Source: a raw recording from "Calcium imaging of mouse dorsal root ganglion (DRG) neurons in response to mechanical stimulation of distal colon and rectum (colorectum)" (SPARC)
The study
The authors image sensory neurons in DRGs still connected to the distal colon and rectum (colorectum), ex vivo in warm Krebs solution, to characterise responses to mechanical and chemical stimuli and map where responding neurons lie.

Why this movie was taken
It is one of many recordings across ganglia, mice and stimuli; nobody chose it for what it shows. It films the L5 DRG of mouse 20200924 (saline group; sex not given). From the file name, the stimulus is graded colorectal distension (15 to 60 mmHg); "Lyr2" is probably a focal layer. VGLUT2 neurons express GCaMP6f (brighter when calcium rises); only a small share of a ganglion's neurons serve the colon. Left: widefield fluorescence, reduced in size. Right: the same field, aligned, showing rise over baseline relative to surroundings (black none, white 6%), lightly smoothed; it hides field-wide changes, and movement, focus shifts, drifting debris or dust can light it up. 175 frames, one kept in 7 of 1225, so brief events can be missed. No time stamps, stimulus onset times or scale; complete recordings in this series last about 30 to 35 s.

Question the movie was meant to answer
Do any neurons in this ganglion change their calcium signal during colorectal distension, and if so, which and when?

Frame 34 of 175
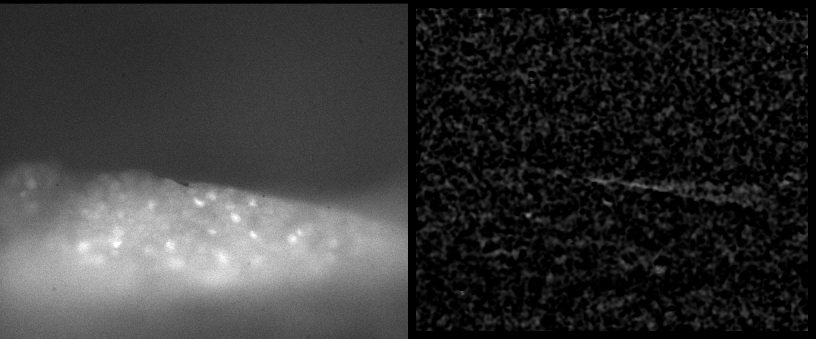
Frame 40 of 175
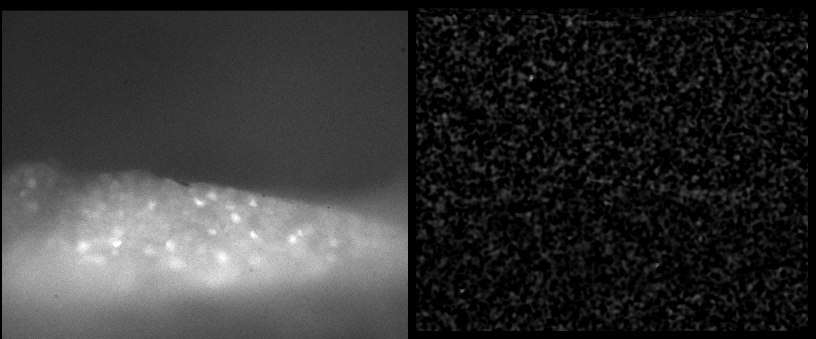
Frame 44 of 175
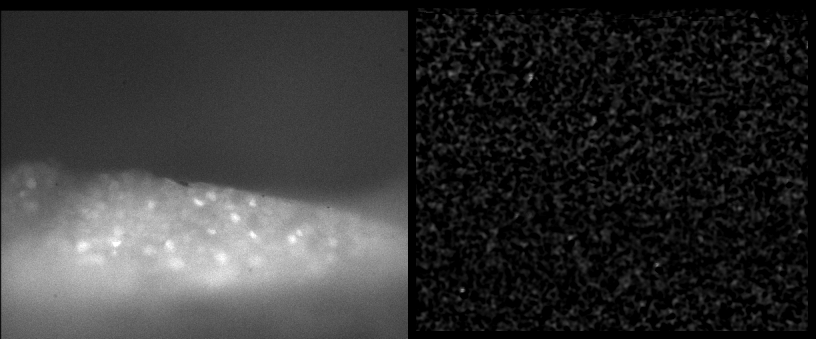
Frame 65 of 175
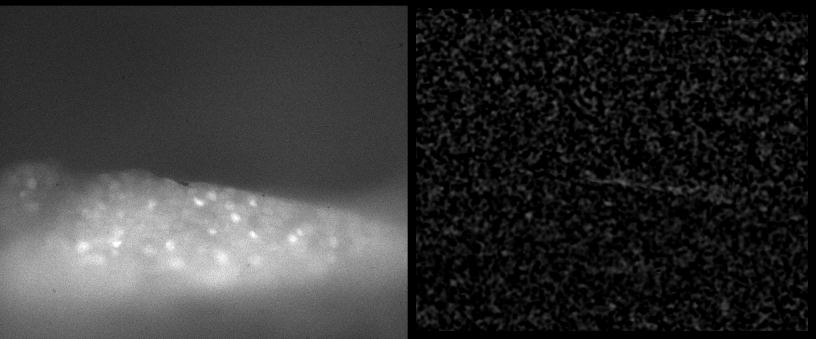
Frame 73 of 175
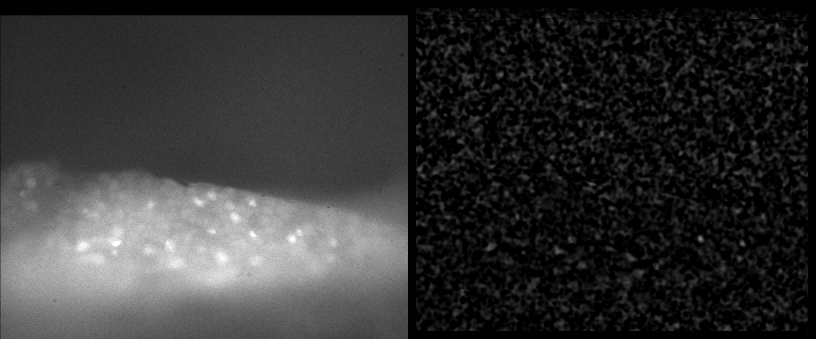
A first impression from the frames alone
One neuron probably fires a brief burst about a second into the second stretch, with no slide to explain it. Seen: a compact spot is absent at frames 44 and 45, is the brightest mark in the map at frame 50 and is gone by 55. My notes place it at frames 46 to 53, about 1.5 s at the usual recording length. The ganglion is still, and the margin and crescent stay absent, so the event is separate from the position marks that dominate this movie. Its centre reaches the top of the display range, so the 6% in my notes may be a lower bound. Known: calcium entry during a short burst, followed by clearance, gives a brief GCaMP6f rise; earlier L5 colorectal afferents in this preparation were high-threshold. Inference: a rapidly adapting or delayed colonic afferent, a spontaneously active neuron, or a neuron excited by traction on the nerve. The delay after the slide fits a simple onset afferent poorly.

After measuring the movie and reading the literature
One sensory neuron flickers once during bowel stretch
One cell-sized spot at the edge of a mouse sensory ganglion brightened by about 5% for about a second during the second of four bowel stretches, most likely a few nerve impulses in one neuron, but it happened only once and nothing shows that the stretch caused it.

Three decisive tests could not be run: full-rate frames, a colon label, and repeated distension of this soma in focus. What follows rests on 1 event in 1 soma, in 1 of 4 steps and 1 of 5 movies.

Sensory neurons of the colon are rare in L5, and brief firing in one would appear as a soma-sized brightening. Such a brightening is there. At the upper margin a spot rises 4-6% over its surroundings between frames 46 and 53 and is within noise of baseline from 59. It is in the left fluorescence panel as well as the map, its ring stays flat, and it scores 3.28 in a still-period scan against 1.38 for the next best. The tissue did not slide: the alignment border stays at 10-11 pixels from frame 40 to 64.

The border supplies the missing stimulus timing. It steps at frames 9, 40, 73 and 106, further each time, which fits the published 5-second steps from 15 to 60 mmHg. Inferred from that, the event starts 1.2-1.4 s into the second step and lasts about 1.3 s at quarter height. The laboratory reports single-spike transients above 3.5% lasting 1.31 s, tied to spikes by electrode in an earlier paper, so size and duration are physiological. The shape fits about three spikes within 0.7 s better than a symmetric bump, and both better than one spike. This favours the first reader's short burst, but with 24 samples and free parameters it is not proof; a simpler decay fit did slightly worse than the bump, and a non-neuronal flash remains possible.

A link to distension is not shown. Steps 1, 3 and 4 gave nothing comparable, though high-threshold afferents answer 30, 45 and 60 mmHg. Single-frame rises at 77 and 129 lie near transitions and are uninterpreted. The sister recording, probably a repeat, is silent at the same place, but this is weak: a half-sized, blurred copy of the event would have been missed there. Steps fill 55% of the movie, so a random event would fall in one about half the time. Three other movies gave no clear brief counterpart.

I conclude that this is probably (0.8) one neuron's ordinary calcium transient, with spontaneous or incidental firing at least as likely as a colonic response. The paper's text and captions do not identify this cell, but the kind of event is well known.

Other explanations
1. Distension-evoked colonic afferent (0.32). For: inside the second step (30 mmHg if the published order holds); L5 colorectal afferents in the 2019 paper were 7 of 7 high-threshold. Against: responds in 1 of 3 steps where that class fires (30, 45, 60 mmHg) and not in the sister recording (weak test); delay 1.2-1.4 s; L5 held 0.9% of colorectal afferents there.
2. Spontaneous, incidental or traction-excited firing (0.48). For: 1 event, not repeated at larger displacements. Against: traction alone should act more at steps 3 and 4; no stimulus-free recording gives a base rate, so this is not tested.
3. Particle or other non-neuronal flash (0.2). For: one-off; a symmetric bump fits better than one or two spikes; slow or shifting marks occur in other movies. Against: no travel over frames 48-52, soma-sized, on or near a faint soma (suggestive only, p about 0.06).
Movement, focus, optical dust or map artefact (together under 0.05, included in 3). The border is constant, the ring flat and no other tissue spot changed; a dark speck lies about 9 px away but did not change visibly. The neighbour-jitter test was inconclusive. Processing: the spot is in the left panel before the rise map's smoothing, but that panel is resized and aligned; frame thinning cannot create an 8-frame local rise, though it hides its fine shape.

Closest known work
Nearest: PMC7991386 (opened): same lab, preparation and indicator; single-spike transients above 3.5%, about 1.3 s at 0.5 Hz stimulation. Same size and duration; differs in that spikes were timed and repeated. What is left as new is only one unrepeated event in one L5 soma. 
PMC6513768 (opened): electrode and GCaMP6f together tie transients to spikes; 7 of 791 colorectal afferents in L5, all high-threshold; only a few spikes at threshold. Differs: cells classed by responses at 30, 45 and 60 mmHg; this one responded once. 
PMC11017743 (opened, passages): spontaneous transients in L4 DRG neurons in vivo, GCaMP6s, silenced by lidocaine. Same kind of event; differs in indicator, ganglion and inflammation. 
PMC3791392 (opened, passages): ongoing calcium discharge in spinal afferent endings under maintained stretch; differs in site and in being sustained. 
PMC12140901 (not opened, search opening only): vascular movement in an injured ganglion excites neurons through Piezo2; a lead only.

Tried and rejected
Simultaneity of Lyr1 and Lyr2 (a two-camera system exists): motion steps match and background flicker correlates at 0.69 overall, but not within plateaus (-0.01); dust lies at the same image positions while tissue is offset by 29 and 51 px. This favours two sequential runs of one protocol; not proven. 
First scan, including step transitions: swamped by movement hits; replaced by a still-period scan with an injected control. 
My earlier reading that one spike is enough: a single-spike shape fits poorly, so dropped in favour of a few spikes. 
Tissue-jitter test: y correlation 0.03, x 0.57 over five frames, inconclusive. 
Sliding-window scan of other movies gave transition hits; redone on plateaus. 20201009 showed no border steps, so main-movie windows were used there.

